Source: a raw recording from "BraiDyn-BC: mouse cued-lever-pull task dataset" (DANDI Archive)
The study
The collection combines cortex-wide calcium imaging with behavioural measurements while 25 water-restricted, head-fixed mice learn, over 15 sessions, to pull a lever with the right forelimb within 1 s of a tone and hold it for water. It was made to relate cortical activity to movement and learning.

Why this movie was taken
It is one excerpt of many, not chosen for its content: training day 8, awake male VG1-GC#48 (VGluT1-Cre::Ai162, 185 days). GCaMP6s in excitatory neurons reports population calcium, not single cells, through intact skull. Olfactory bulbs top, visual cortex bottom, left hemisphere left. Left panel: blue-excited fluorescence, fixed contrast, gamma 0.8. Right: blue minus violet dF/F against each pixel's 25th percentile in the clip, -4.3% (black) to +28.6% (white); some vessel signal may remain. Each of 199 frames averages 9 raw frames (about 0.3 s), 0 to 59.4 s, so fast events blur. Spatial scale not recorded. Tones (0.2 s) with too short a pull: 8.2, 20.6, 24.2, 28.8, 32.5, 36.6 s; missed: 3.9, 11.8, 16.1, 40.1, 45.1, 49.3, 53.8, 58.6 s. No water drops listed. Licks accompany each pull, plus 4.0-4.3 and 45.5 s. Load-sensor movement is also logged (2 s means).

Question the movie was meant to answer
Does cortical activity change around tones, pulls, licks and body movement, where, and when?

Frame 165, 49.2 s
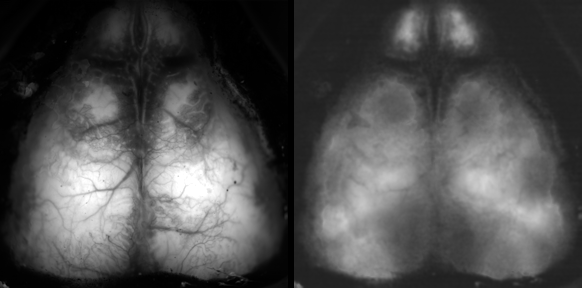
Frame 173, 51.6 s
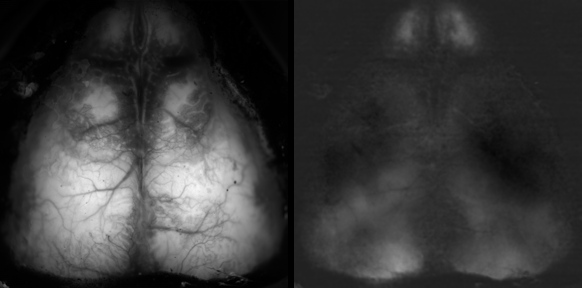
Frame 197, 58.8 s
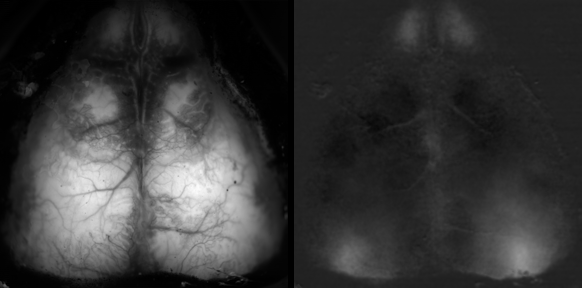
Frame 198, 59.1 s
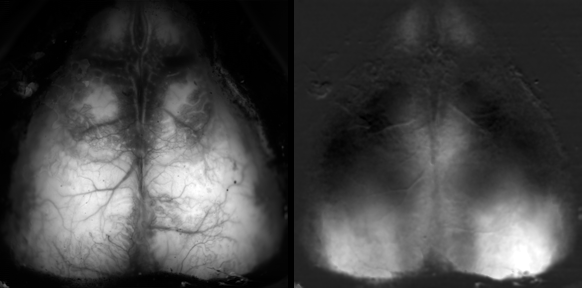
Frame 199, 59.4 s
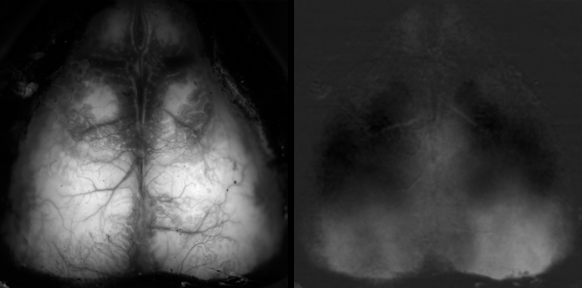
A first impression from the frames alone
Second posterior burst shares the midline partner but has the opposite V1/higher-visual balance. Seen: small paired foci present from 57.9 s, before the 58.6 s tone, expand by 59.1 s into broad posterior fields with a straight right medial border and lose about half their rise by 59.4 s. Retrosplenial and medial frontal cortex rise again and lateral frontal cortex is low, as at 23.1 s, but here probable V1 dominates instead of its surround. Inference: one midline-linked event type can engage V1 or higher areas separately. Alternatively these are two causes, for example tone-triggered arousal added to existing foci here and an internal event at 23.1 s.

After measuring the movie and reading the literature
A brief visual-cortex and midline burst, usually V1-weighted
The sudden flash of activity in this mouse's visual cortex at the end of the clip is real, but it is the ordinary form of a brief visual-plus-midline burst that recurs in its other recordings; the odd one out is the earlier burst at 23 s, and nothing shows that the tone caused the later one.

At 59.1 s the mouse's visual cortex brightens abruptly on both sides, more on the right, together with retrosplenial and medial frontal cortex, while lateral frontal cortex stays below baseline. Probable V1 reaches 16% and 25% and loses 85% of its one-frame rise by the next frame. Blue-only fluorescence shows the same picture, and the slight image shift of about 0.2 pixel can make at most 0.7% in the areas tested. Averaging over 0.3 s hides any fast sequence, but adding up three frames keeps the result.

The contrast with 23.1 s holds. V1 rises equally in both bursts (+14), but the surrounding higher areas rise by 9 in the later and 16 in the earlier. This is a shift of weight, not a swap of areas: the increment maps correlate 0.90.

What changes is which burst needs explaining. In this animal's three clips I counted 16 bursts with the posterior-plus-midline layout, and 15 favour V1. The 59.1 s burst is typical; the 23.1 s burst lies 3.6 SD outside the rest. That rarity is fragile: a looser detector gives 23 events, 21 favouring V1, and leaves 23.1 s only 1.8 SD out. Similar bursts occur in one other mouse, and none in awake mouse #130. One event type with a variable V1 share is the better reading, but separate engagement of V1 and higher areas rests on essentially one event.

The tone is a weak candidate. Paired foci preceded it, none of the 13 other tones in this clip is followed by such an event, and one coincidence among three events has chance probability 0.50.

What triggers the bursts is untested, because eye video and a retinotopic map were not available. The layout matches the network driven by visual stimulation: V1, higher areas, retrosplenial and M2/cingulate cortex (PMC4458613). The rate is of the order of saccades in head-fixed mice, which excite V1 even without retinal input (PMC9534749). I infer a gaze shift, blink or visual change, at 50%.

Two side results are hints only. Image shift follows the brightness centroid (r -0.83 here, same sign in five other movies), and registration was estimated on blue images, but my simulation did not reproduce a bias. And bursts come sooner before a pull than random times in all four movies with events, pooled p 0.02, with only one movie significant alone.

The source passages I read do not report these events. What remains new is small: untriggered single events of a known network with a varying V1 share.

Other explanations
1. Tone-evoked arousal on existing foci (about 12%). For: f198 is 0.5 s after the 58.6 s tone. Against: 0 of the 13 other tones in this clip is followed within 0.9 s by a default-detector event; other events lag the last tone by 2.5-25 s; one of three events landing within 0.9 s after a tone has chance probability 0.50. Modulation of this single event is not excluded.
2. Two unrelated causes at 23.1 and 59.1 s (about 20%). For: f78 is atypical under most settings. Against: same midline layout, similar one-frame time course, high map correlation.
3. Movement or registration artefact (about 3% for the burst). The relief is a rigid whole-image shift, equal over cortex, bulb and debris. Across frames it follows the brightness centroid (r -0.83 here; -0.43 to -0.79 in five other movies, the weakest, #130 anaesthetised, having rho only -0.14). The authors estimated rigid displacement from blue images and applied it to both channels, so activity may bias registration. A smooth-gain simulation of shift estimation gave zero shift, which does not support that mechanism, so a real small movement is not excluded.
4. Hippocampal-ripple event (about 10%). Against: around awake ripples glutamate rises in all regions with RSC among the weakest, and voltage falls most in RSC (PMC9876570).
5. Event tied to preparing a lever pull. Events precede the next pull by median 1.3 s versus 2.45 s for random times (p 0.02). The direction is the same in 4 of 4 movies with events, but only one is below 0.05 alone (p 0.24, 0.17, 0.009, 0.08). Post hoc; f198 cannot be tested.

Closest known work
Nearest: PMC4458613 (opened, passages): transcranial GCaMP3; gratings activate V1, lateral and medial higher areas, RS and M2/AC. Same layout; differs in being stimulus-evoked and averaged. Left as new: untriggered single events with a varying V1 share.
PMC9534749 (opened, passages): saccades in head-fixed mice, 3.1 per min, drive V1 after retinal block. Same plausible trigger; unit recordings, no cortex-wide map.
PMC10506534 (opened, passages): saccade-responsive neurons across visual areas, proportions differing by area; no midline or wide-field event.
PMC9876570 (opened, passages): cortex-wide activity around awake ripples; a rival with a different layout.
PMC7096182 (search abstract only): ripple-related neocortical activity largest in RSC.
PMC6892611 (search abstract only): mouse MOs portion encoding contraversive eye movement; fits a medial frontal partner in a gaze event.

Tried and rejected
- Image shift as cause of the burst: rejected on size.
- Body twitch: suspected because f198 and f78 top the shift list. Shift follows brightness and load-sensor 2 s means are low (0.1 and 0.4, record), so not established; a brief twitch is not ruled out.
- Blood-flow correction artefact: rejected, blue-only maps agree.
- Averaging: 9 raw frames are averaged. V1 falls faster than HV in both bursts, so sampling phase could alter the balance; a three-frame sum keeps the order, but sub-0.3 s sequence is unresolved.
- Excerpting: the clip ends at f199, so f198's decay is one frame long. The 25th-percentile baseline cancels almost fully in frame-to-frame increments.
- Tone as sole trigger: not supported.
- Amplitude as explanation of the ratio: rejected.
- Limits: ROIs in other movies aligned by translation only, by eye for #119 and #130, so their zero counts are weak negatives.

